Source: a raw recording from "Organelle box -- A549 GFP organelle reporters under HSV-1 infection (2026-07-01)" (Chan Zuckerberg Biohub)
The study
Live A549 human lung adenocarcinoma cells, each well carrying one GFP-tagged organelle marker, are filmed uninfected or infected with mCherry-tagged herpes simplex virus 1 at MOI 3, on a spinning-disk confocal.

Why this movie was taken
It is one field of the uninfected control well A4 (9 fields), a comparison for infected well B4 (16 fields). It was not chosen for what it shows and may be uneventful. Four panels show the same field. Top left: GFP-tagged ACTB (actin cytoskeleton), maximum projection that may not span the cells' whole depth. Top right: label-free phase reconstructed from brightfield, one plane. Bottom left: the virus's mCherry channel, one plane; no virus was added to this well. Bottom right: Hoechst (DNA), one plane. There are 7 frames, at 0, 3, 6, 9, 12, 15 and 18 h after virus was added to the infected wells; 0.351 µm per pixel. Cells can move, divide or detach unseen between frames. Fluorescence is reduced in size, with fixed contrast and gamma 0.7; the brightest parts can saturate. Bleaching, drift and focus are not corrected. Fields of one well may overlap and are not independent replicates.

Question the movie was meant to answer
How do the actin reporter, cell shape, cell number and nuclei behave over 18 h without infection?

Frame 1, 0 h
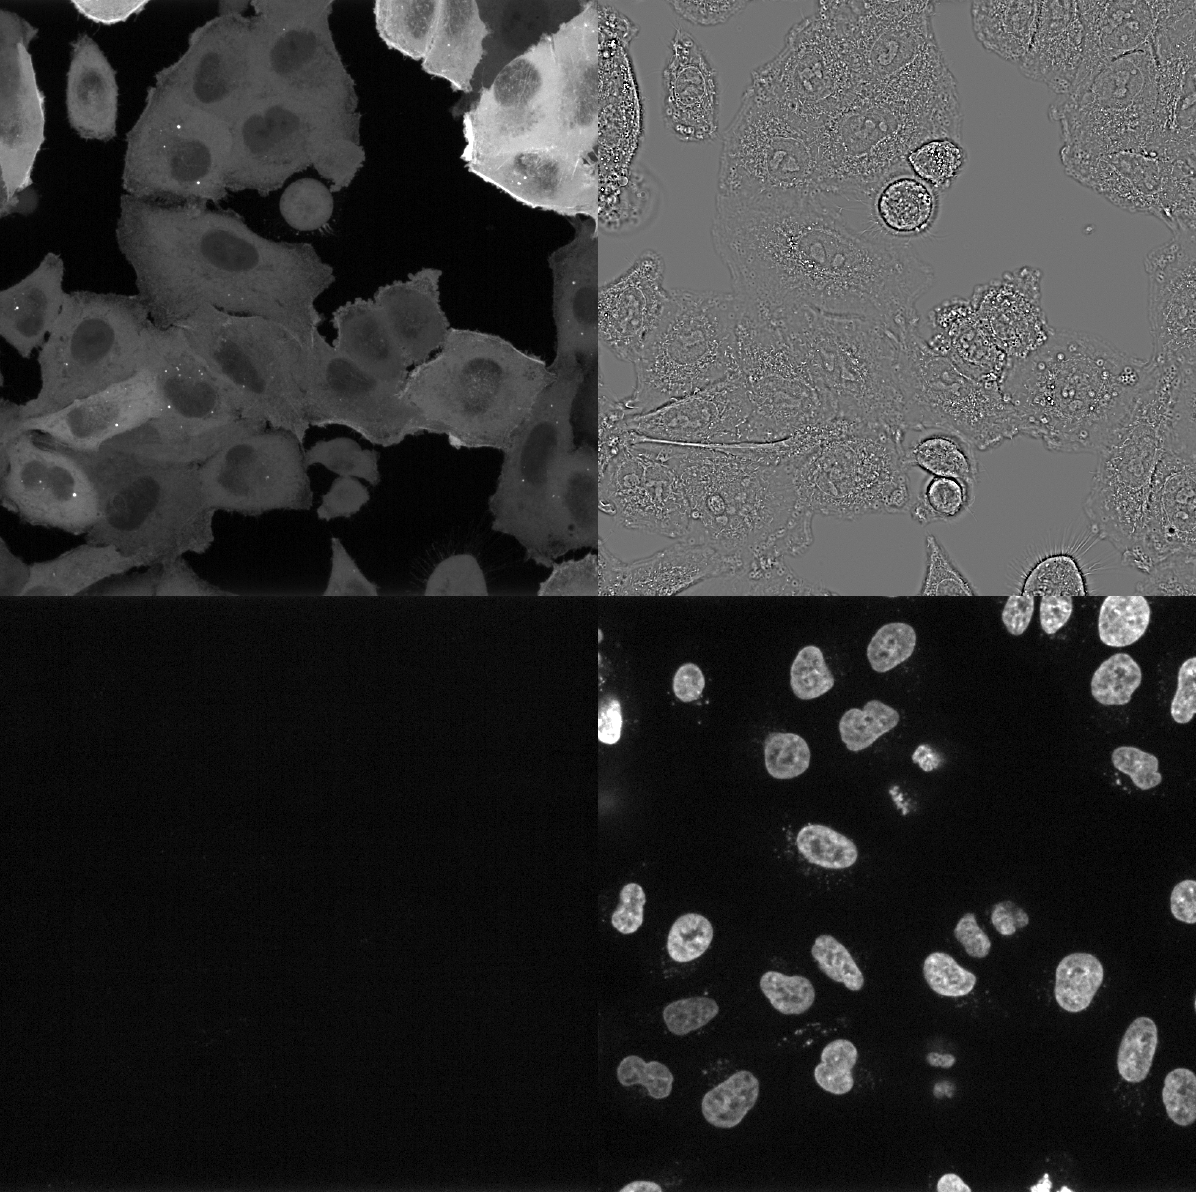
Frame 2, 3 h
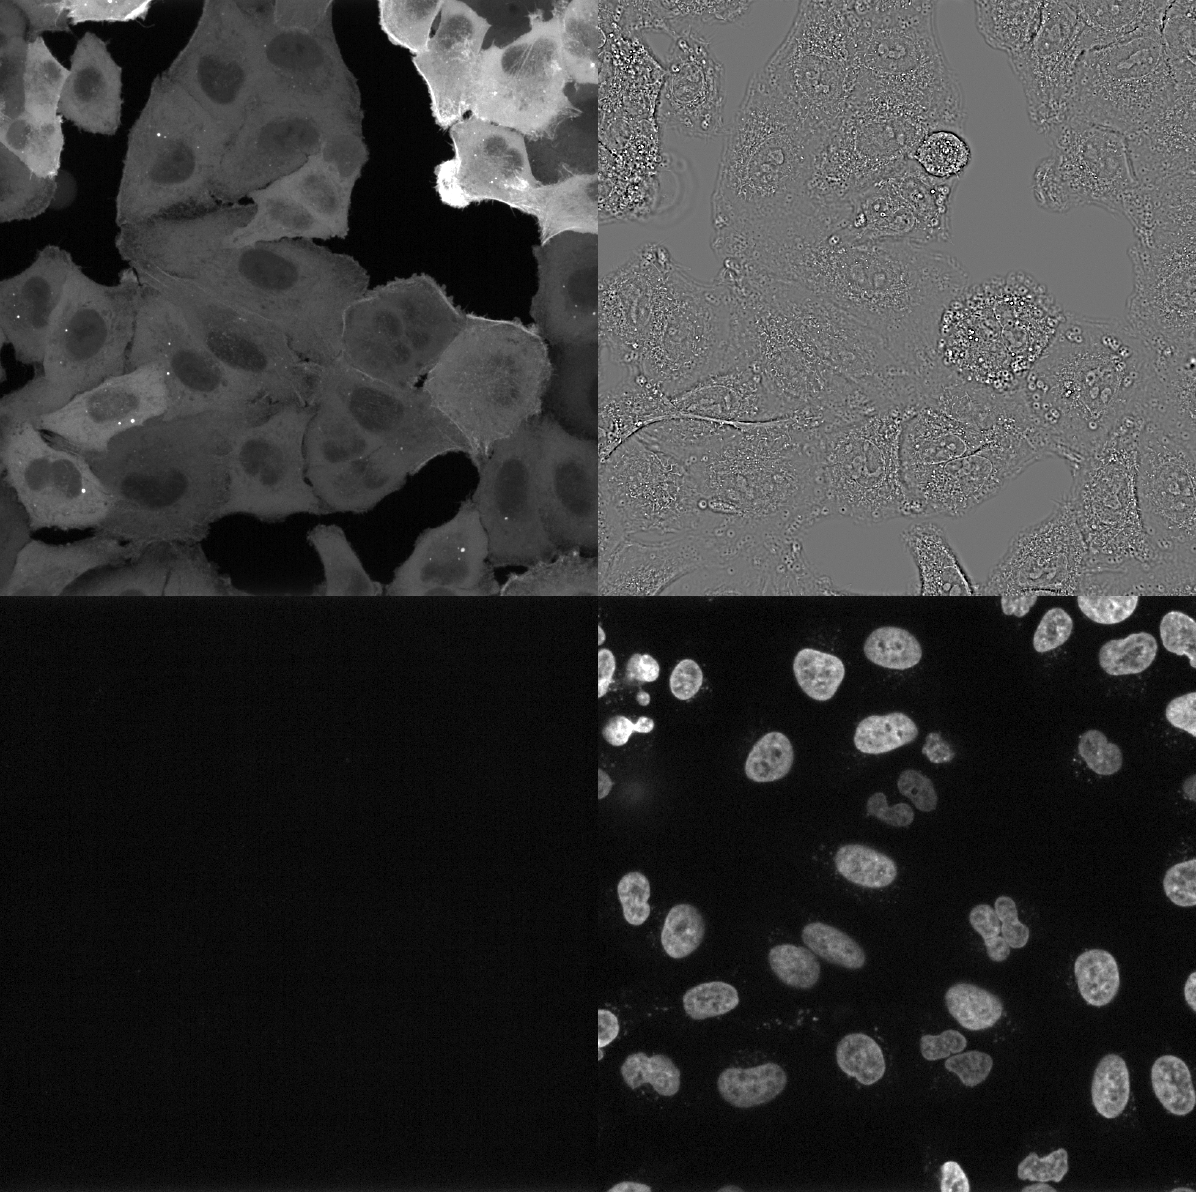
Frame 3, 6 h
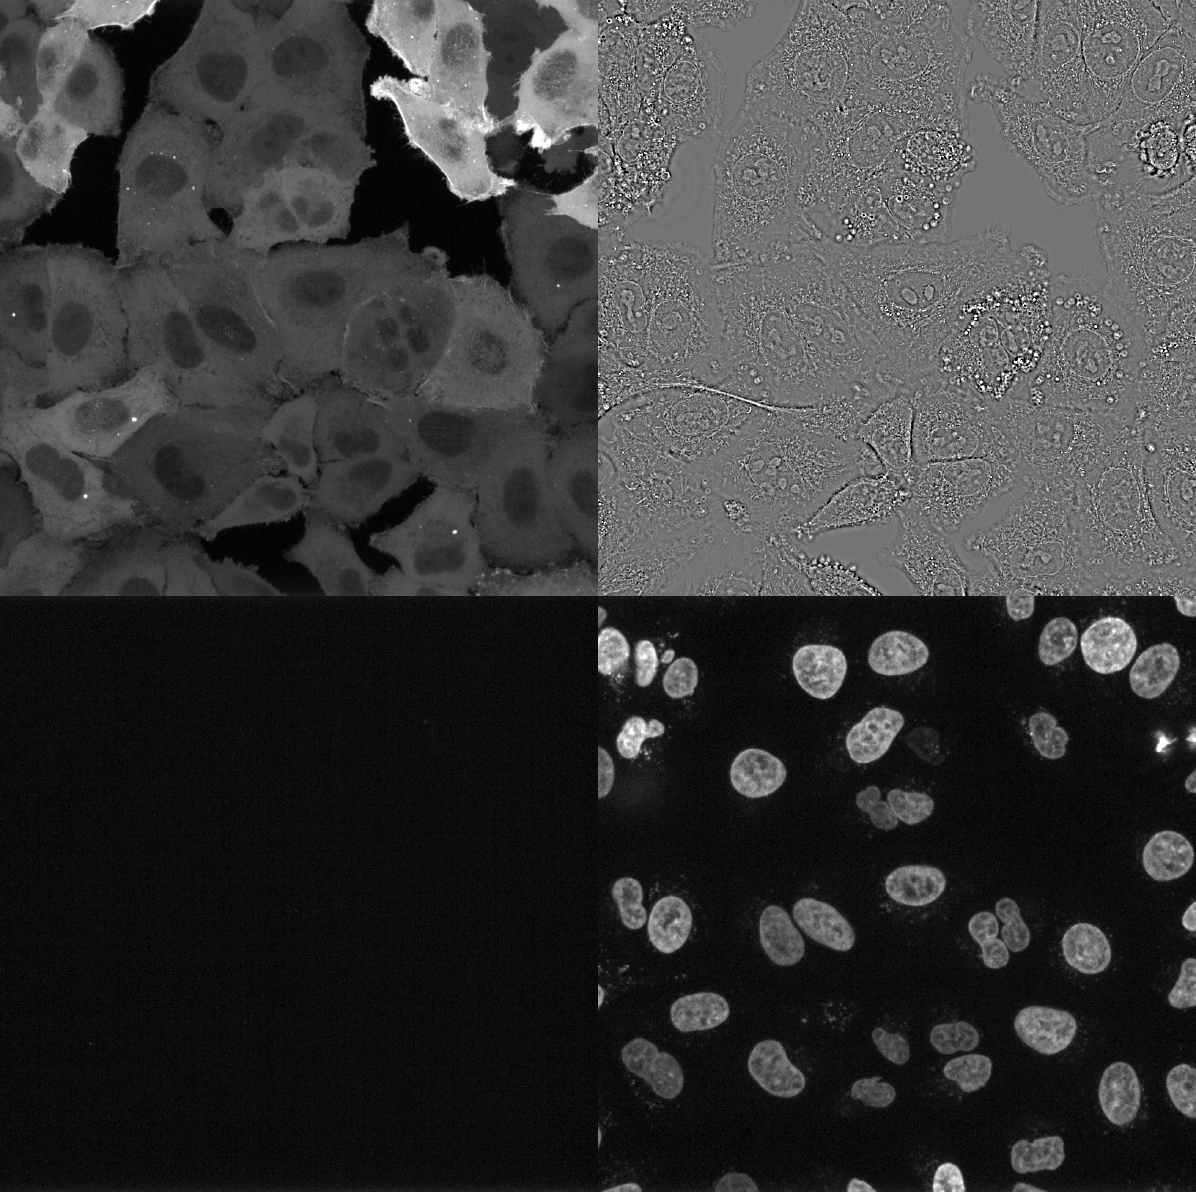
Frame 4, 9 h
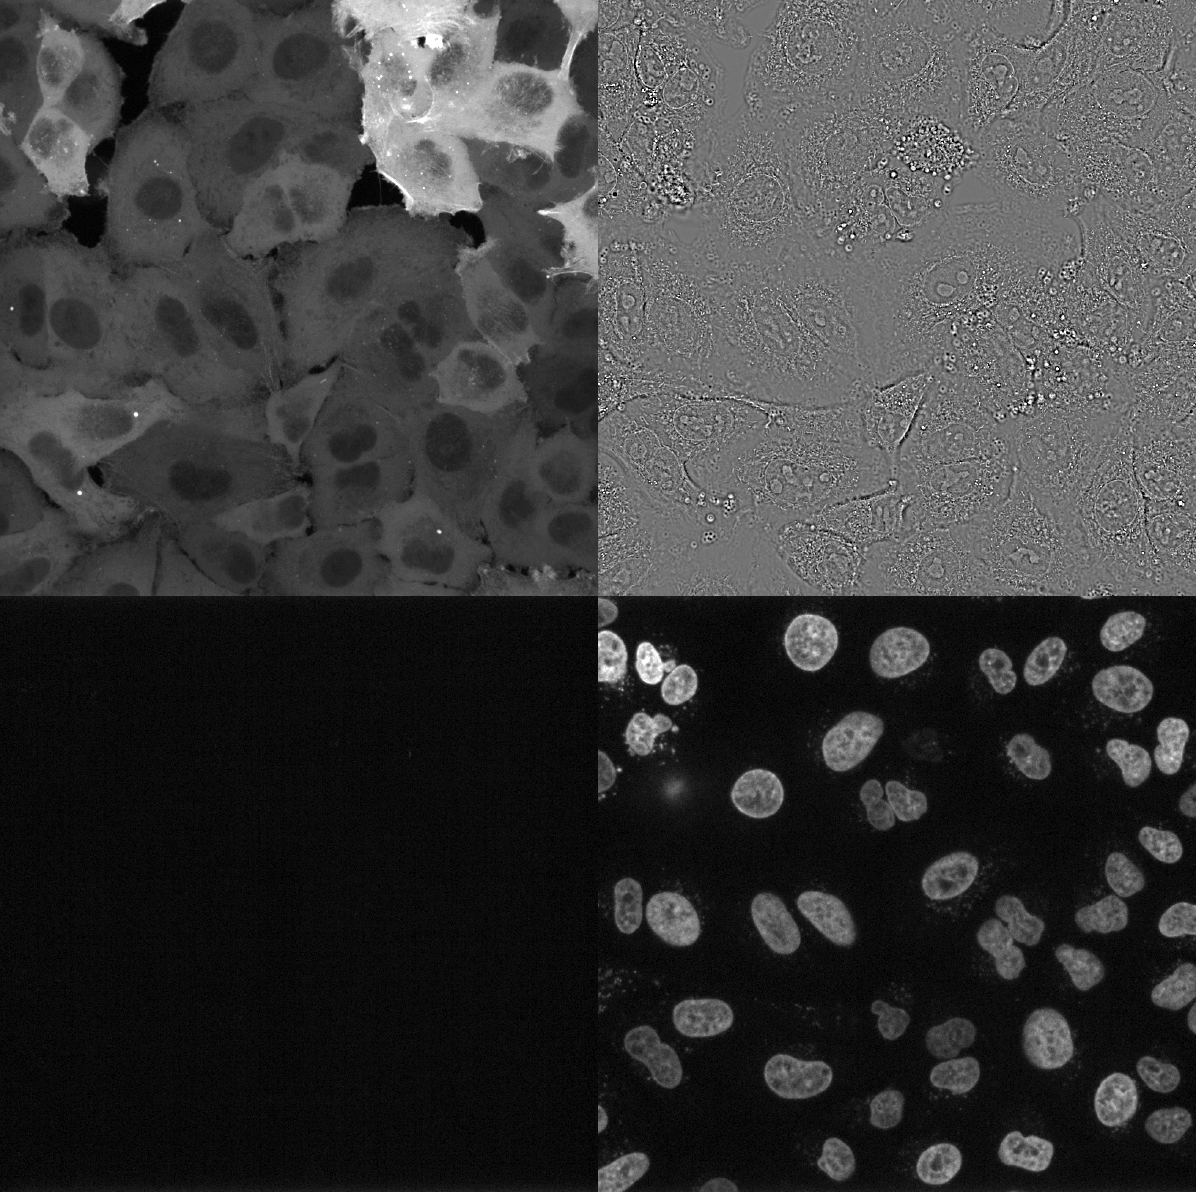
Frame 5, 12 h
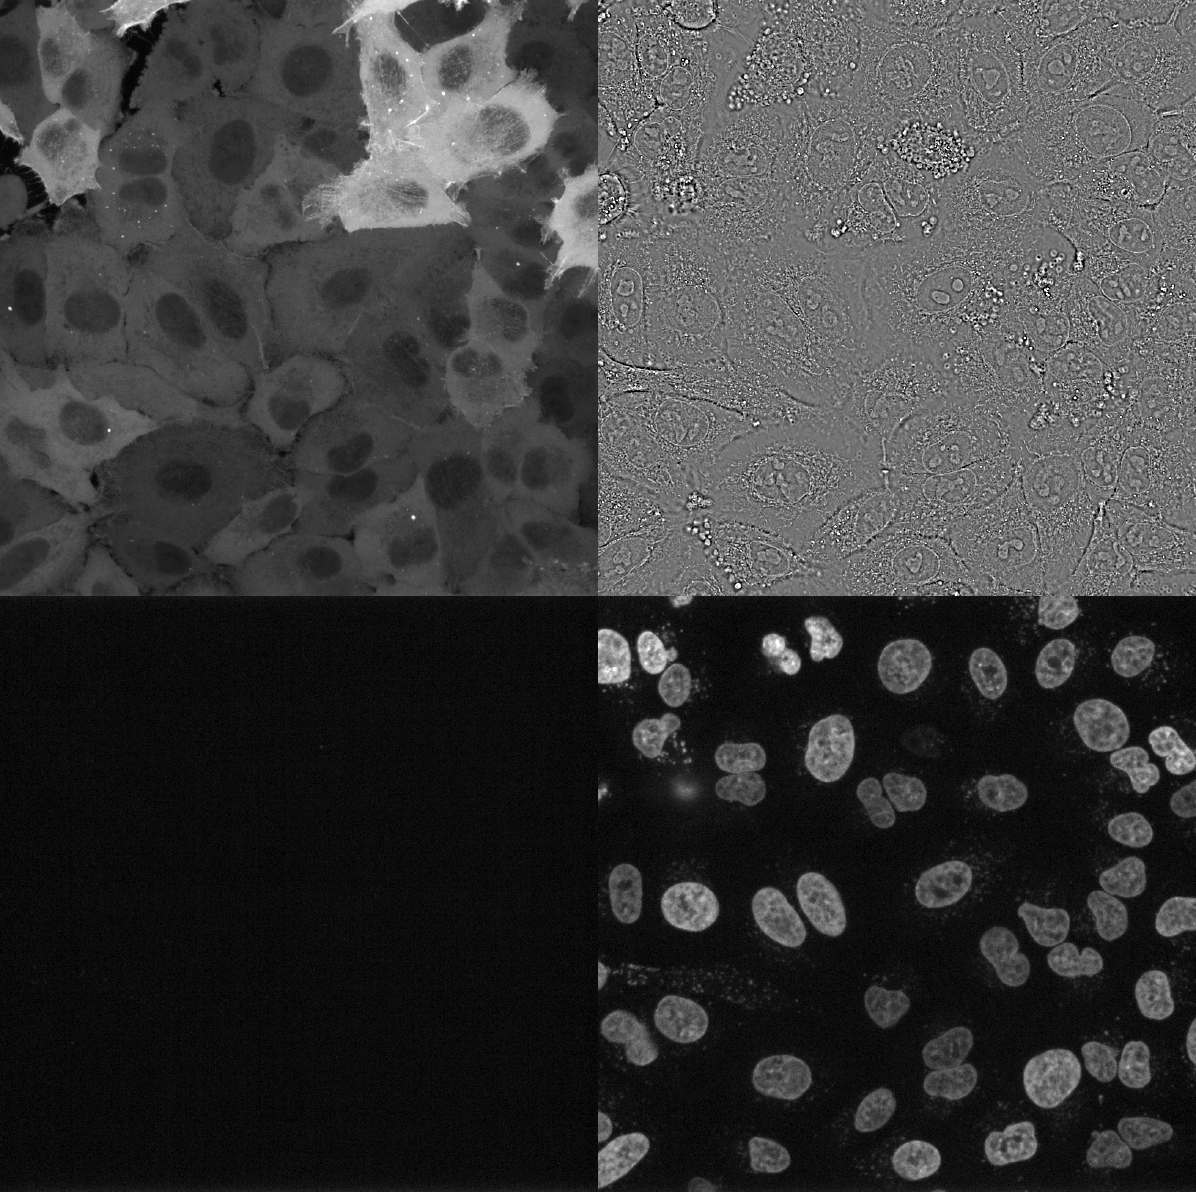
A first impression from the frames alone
An apparently stalled mitotic cell flattens without visible division and keeps an almost Hoechst-negative nucleus for 12 h. Seen: compact ragged chromatin at 0 h is dimmer but still compact at 3 h. At 6 h the cell is flat and granular in phase, with one sharp but very faint nucleus and a GFP-ACTB shadow, and this persists to 18 h. The notes measured a more than fivefold Hoechst drop from 3 to 6 h, against about a sixth in an undivided neighbour. The sharp outline and shadow argue against simple defocus or rapid lysis. Inference: the cell may have slipped out of mitosis and then lost or excluded dye, or lost chromatin. An unseen division with the sister leaving the area is not excluded. Ordinary decondensation lowers local brightness but should not by itself remove integrated signal.

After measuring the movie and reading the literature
One living lung cancer cell lost DNA stain
One uninfected lung cancer cell that was rounded up at the start flattened, and within three hours its nucleus, still visibly intact, lost most of its DNA stain; dye leaving the cell is the likeliest reason but was not tested, and a failed division is not supported.

The tests that would decide the cause cannot be run on this file: there is no Hoechst z-stack, no efflux inhibitor and no restaining. The event is one cell in one of four control fields, and the only other rounded granular cell seen to flatten kept its stain.

What is seen is solid. A cell rounded at 0 and 3 h is flat and granular by 6 h, with a nucleus almost dark in Hoechst until 18 h. After undoing the display gamma, its centre falls from 59 to 8 between 3 and 6 h, while two neighbours lose about a sixth to a fifth. It is the largest fall among 610 tracked steps, before and after correction for the field. The nucleus remains: its edge at 9-18 h is as sharp as in-focus nuclei, unlike a defocused blob in the same movie, and GFP and phase show its outline.

Could the single slice have produced it? In part. The area doubles, which allows about twofold dimming, and a nucleus thinner than the slice could lose more. But 33 nuclei that grew by over 1.4-fold showed no general dimming (median 0.97). The GFP projection does not affect the Hoechst value. Three-hour gaps leave replacement or an unseen division possible.

The mitotic label is not supported by form: one lobed body with holes, not a plate. I cannot exclude it by brightness, since a tight mask makes it brighter than two neighbours at 0 h, and most other rounded cells viewed were mitotic.

Hoechst in this well is not a fixed measure of DNA. An in-focus nucleus of stable area in A_4_5 nearly doubled and then halved over 9 h, and one in A_4_4 rose over twofold in 3 h. Stable-area rises above 1.5-fold occur in all four fields. Changing dye content in a living cell is therefore the best account (about 55%). The nearest paper opened reports an A549 subpopulation that exports Hoechst, sensitive to an ABCG2 inhibitor, and re-formed by clones; another warns of efflux in live imaging. That this cell used a pump, and that spreading triggered it, are untested; the second idea has one case for and one against.

What is left as new is small: one filmed example. Its use is as a caution against reading Hoechst brightness in these movies as DNA content or death. The record describes none of this and has no paper.

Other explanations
Single-plane geometry alone (about 15%): a compact nucleus fills the slice, later is thinner than it or mostly off-plane. For: timing with flattening; dividing nuclei out of plane look faint elsewhere (A_4_4 12 h, A_4_0 12 and 15 h). Against: sharp edge, 12 h persistence, and no general dimming in 33 growing nuclei. Not excluded with one plane.
Replacement (about 10%): another granular cell with a faint nucleus took the place. For: 3 h gaps. Against: same place and texture, continuous GFP lobe, no second nucleus visible at 0 or 3 h.
Injured, over-stained cell that recovers, or slow death with chromatin loss (about 9%). For: rounding, granules, 125 at 0 h. Against death: intact nucleus and attached cell at 18 h.
Unseen division, sister gone (about 6%): explains 2-fold, not 4- to 7-fold. The adjacent metaphase cell's daughters brightened from 26 to 42.
Mitotic slippage (about 5%): no plate or condensed arms seen, though most of 12 rounded cells viewed in the other fields were mitotic by eye and only 2 looked interphase, so rounding alone leans towards mitosis. It would not itself remove dye.
Bleaching, gain change, repeated frame: rejected.

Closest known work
PMC5113006 (opened, passages) is the nearest: A549, Hoechst 33342, ABCG2 inhibitor FTC, 18-20% side population, 2% just after passage, clones re-form both states. Same: cell line, dye, varying staining. Differs: flow cytometry and modelling. Left as new: one cell followed on film while its stain falls as it spreads; no mechanism is added.
PMC6123973 (opened, passages): live imaging of Hoechst content; warns that cells efflux Hoechst to varying degrees and that inhibitors may be needed. Differs: efflux in H322 appeared insignificant.
PMC3240619 (opened, passages): C2C12 time-lapse; a characteristic Hoechst drop marks division. Differs: linked to division.
PMC6000669 (abstract only): A549 side population 5.93%, 0.32% with verapamil.
PMC3756282 (abstract only): lung cancer side population cells and ABCG2.
PMC7098889 (abstract only): mitotic slippage; no mitosis is shown here.

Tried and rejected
Segmentation merged brighter neighbours with the faint nucleus at 6, 15 and 18 h; replaced by a disc with local background. Other flagged objects: out-of-focus debris, a nucleus entering metaphase. A fading nucleus in A_4_0 probably divided between 12 and 15 h, so it is not counted as dye loss. My first draft said faint cells appear able to divide: two faint nuclei in two cells follow in A_4_5, but the division itself was not filmed. A link between flattening and dye loss was tested: not supported in 33 growing nuclei or in the A_4_5 cell; a second interphase-like rounded cell, in A_4_4, stayed contracted and gives no test. Literature searches found no film of this event.

